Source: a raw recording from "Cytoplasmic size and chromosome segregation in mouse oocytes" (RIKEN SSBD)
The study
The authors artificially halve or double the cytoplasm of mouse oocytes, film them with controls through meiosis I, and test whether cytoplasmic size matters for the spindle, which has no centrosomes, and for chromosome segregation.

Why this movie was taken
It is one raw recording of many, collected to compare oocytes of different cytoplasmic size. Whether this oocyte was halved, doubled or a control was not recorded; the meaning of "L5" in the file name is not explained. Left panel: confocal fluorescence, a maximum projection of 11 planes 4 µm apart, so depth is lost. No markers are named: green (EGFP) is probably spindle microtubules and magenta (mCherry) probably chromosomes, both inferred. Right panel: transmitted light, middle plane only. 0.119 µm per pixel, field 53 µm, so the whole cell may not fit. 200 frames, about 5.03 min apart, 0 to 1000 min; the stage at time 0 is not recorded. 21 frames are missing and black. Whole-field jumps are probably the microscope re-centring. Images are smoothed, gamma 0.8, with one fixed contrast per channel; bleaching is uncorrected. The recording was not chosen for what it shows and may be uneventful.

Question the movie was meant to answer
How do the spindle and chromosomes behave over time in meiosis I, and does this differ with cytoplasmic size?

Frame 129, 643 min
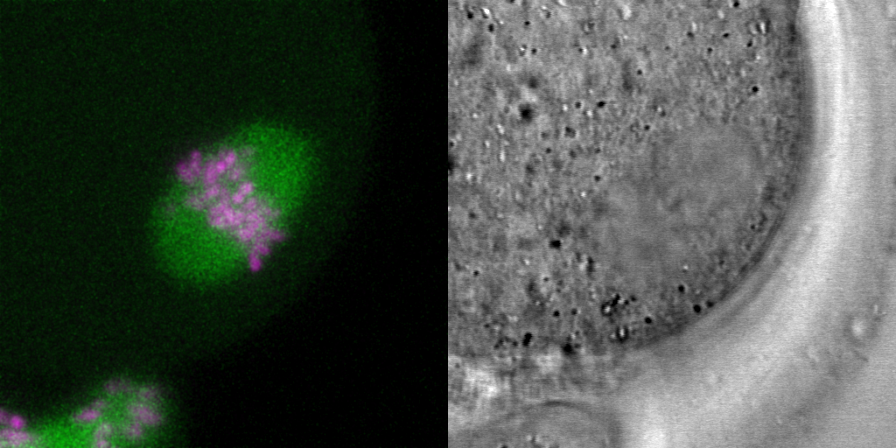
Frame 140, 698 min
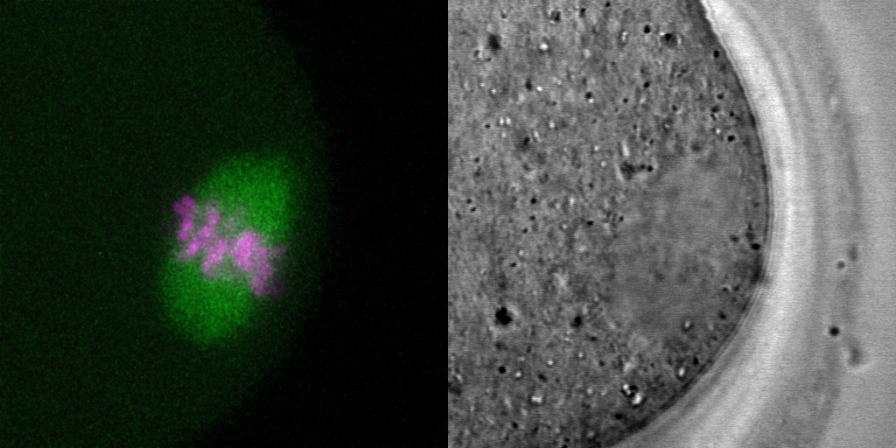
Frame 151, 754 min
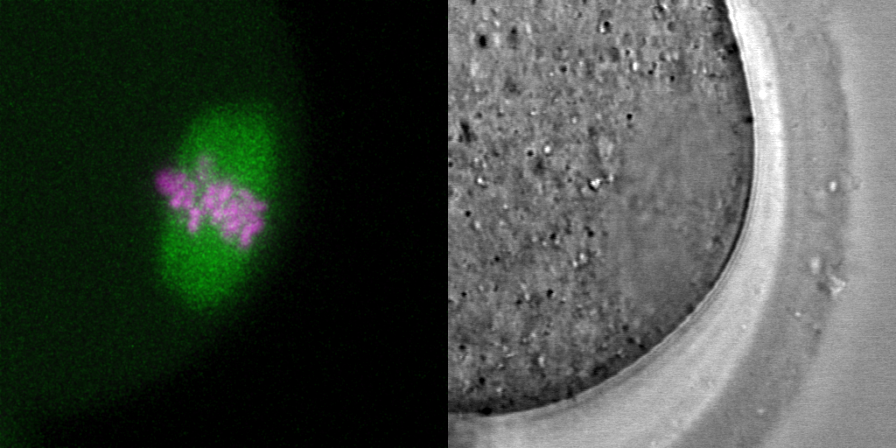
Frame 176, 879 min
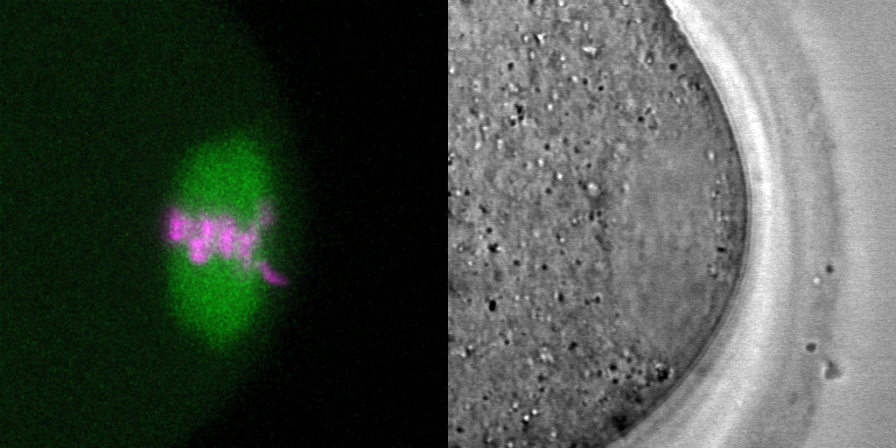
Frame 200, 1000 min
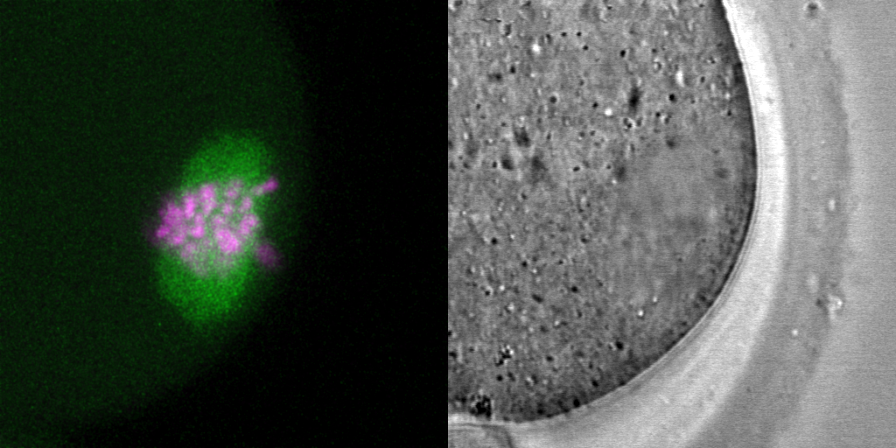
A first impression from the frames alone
Plate departures recur at the cortex-facing end. Seen: rods or bodies project from the cortex-facing end at about 628, 643, 714, 739, 824, 854-884, 910, 970 and 1000 min. The last bivalent to join the meiosis I plate (342-367 min) also sat at the cortex-facing margin. Outliers do occur elsewhere (598 and 824 min), so this is a bias, not a rule. The notes treat the excursions as scattered. Inference: chromosomes there may have fewer microtubules or may be pushed by cortical actin or cytoplasmic flow. One repeatedly unstable chromosome could also cause it. Bodies at the spindle edge are easier to see, which could exaggerate the bias.

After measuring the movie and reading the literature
Wandering chromosomes: cortex-side bias not established
In one mouse oocyte, chromosomes repeatedly left and rejoined the second-meiosis plate from both of its ends; a modest excess of short departures at the edge facing the cell surface was measured, but 13 of 69 frames carry more than half of it, so a lasting bias is neither established nor ruled out.

Needed tests come first. Whether departures favour the cortex requires 3D positions; the cause requires kinetochore tracking and changes to actin or flow. None could be run on these projected movies, so the cause is untested.

After the first polar body forms, this oocyte holds a second meiotic spindle close and parallel to the cortex. Chromosomes leave its plate and return. The departures the reader listed are there, most clearly at frames 170-182, but others leave the inner side, at frames 131-136, 144-145, 150-152 and 163-168 among others, and were not listed.

In spindle coordinates, the outermost quarter on the cortical side has a modest excess: 2.08 against 1.03 µm² per frame, interval 0.28 to 1.92, over 69 frames. It remains without the last three, tilted frames. It also shows as more cortical episodes, 9 against 5, and meiosis I frames 66-80 lean the same way in 14 of 14. These count against my reading.

The excess is concentrated in time. Frames 170-182, 13 of 69, carry about 58% of it. Whole-half and 5 µm comparisons include zero. Removing that run and the last three frames leaves 0.35, interval -0.51 to 1.02, but this was post hoc, kept the strong inner run, and cannot exclude an effect. Bodies beyond 6 µm are more often inner at two thresholds (17 to 5, 15 to 4) and equal at the third (4 to 4). Detached pieces are 18 to 5 inner at the lowest threshold but 14 to 18 at the highest (counted). The number of independent episodes is small.

Other movies do not settle it. L18's single meiosis II plate has no significant excess, but lies far from the imaged cortex. One cortex-adjacent spindle in L20, probably meiosis I, does: 25 of 30 frames. I read that as congression or tilt because it vanishes when the plate tightens.

The projection could have produced part of this. Eleven planes 4 µm apart are collapsed, so front and back of the rim fall in mid-plate, tilt looks like departure, and edge bodies show best. Every movie's estimate leans to the cortex, even far from it, so the axis method may also be biased; this was not tested.

My reading, for this oocyte only, is episodic loss and recovery of alignment at both ends, with a cortical preference not established. The nearest opened paper, PMC11442388, describes Aurora B/C maintaining and restoring meiosis II alignment under inhibitors. Only the possible edge preference would be new. The source abstract does not mention it; its full text was unavailable.

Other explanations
Not exclusive of each other.
1. One or two repeatedly unstable chromosomes, perhaps single chromatids, behind frames 170-182. For: similar bodies at the same end over more than ten frames. Identity was not tracked. About 45% for that run; departures from other places need others (frames 132, 164).
2. Projection and tilt. For: frames 198-200 are foreshortened (mean L 23.8 against 25.7 µm in 183-197) and spread in both halves. Against as the whole: frames 125-197 alone keep the excess, and tilt does not explain rods separated from the plate. About 15% as the main cause.
3. A real cortical edge bias from actin or flow. For: quarter excess, meiosis I 14 of 14 frames, L20, and published flow toward the cap (PMC8448345). Against: concentration in one run, halves, far bodies, strong inner episodes. Actin and flow were not imaged. About 12%.
4. Fewer microtubules at that edge. Untested: green is a projection and its background differs between sides. About 5%.
5. The rim is unstable all round. For: bodies at both edges; outer chromosomes biorient less well when KIF11 is low (PMC12457643). Against: edge bodies are easier to see. About 30%, compatible with the main reading.

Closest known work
Nearest: PMC11442388 (opened in passages). Mouse meiosis II; Aurora B/C pools maintain alignment and help restore it when lost; single chromatids misalign first under inhibition. Same: loss of, and return to, the metaphase II plate. Differs: inhibitor-treated; no position relative to the cortex in the passages read. Left as new: only a possible edge preference in one oocyte, not established.
PMC6680117 (opened in passages): 3D tracking in mouse meiosis II; over 20% merotelic or lateral attachments, stable through metaphase II. Same stage; no cortical bias in the passages read.
PMC12457643 (opened in passages): in meiosis I with reduced KIF11, bivalents at the outer equator fail to biorient. 'Outer' is relative to the spindle axis, not the cortex.
PMC8448345 (opened in passages): metaphase II spindle held close and parallel to the cortex by a polarised cortex, with flow. Same geometry; does not deal with plate departures in the passages read.

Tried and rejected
Two references, three thresholds and three distance cuts: short-stub excess survives at 3-3.5 µm in quarters, not in halves or beyond 5 µm. Inner-side bias for far bodies: rejected as threshold-dependent and only 2-4 inner episodes. L20's positive result: set aside after viewing, an inference. Equal-sided exclusion of runs: not done; removing the inner run as well would favour the cortex. Black frames skipped; re-centring is removed by using spindle coordinates. Not checked: whether uneven background shifts the spindle axis, or whether signal loss with depth explains the threshold dependence.

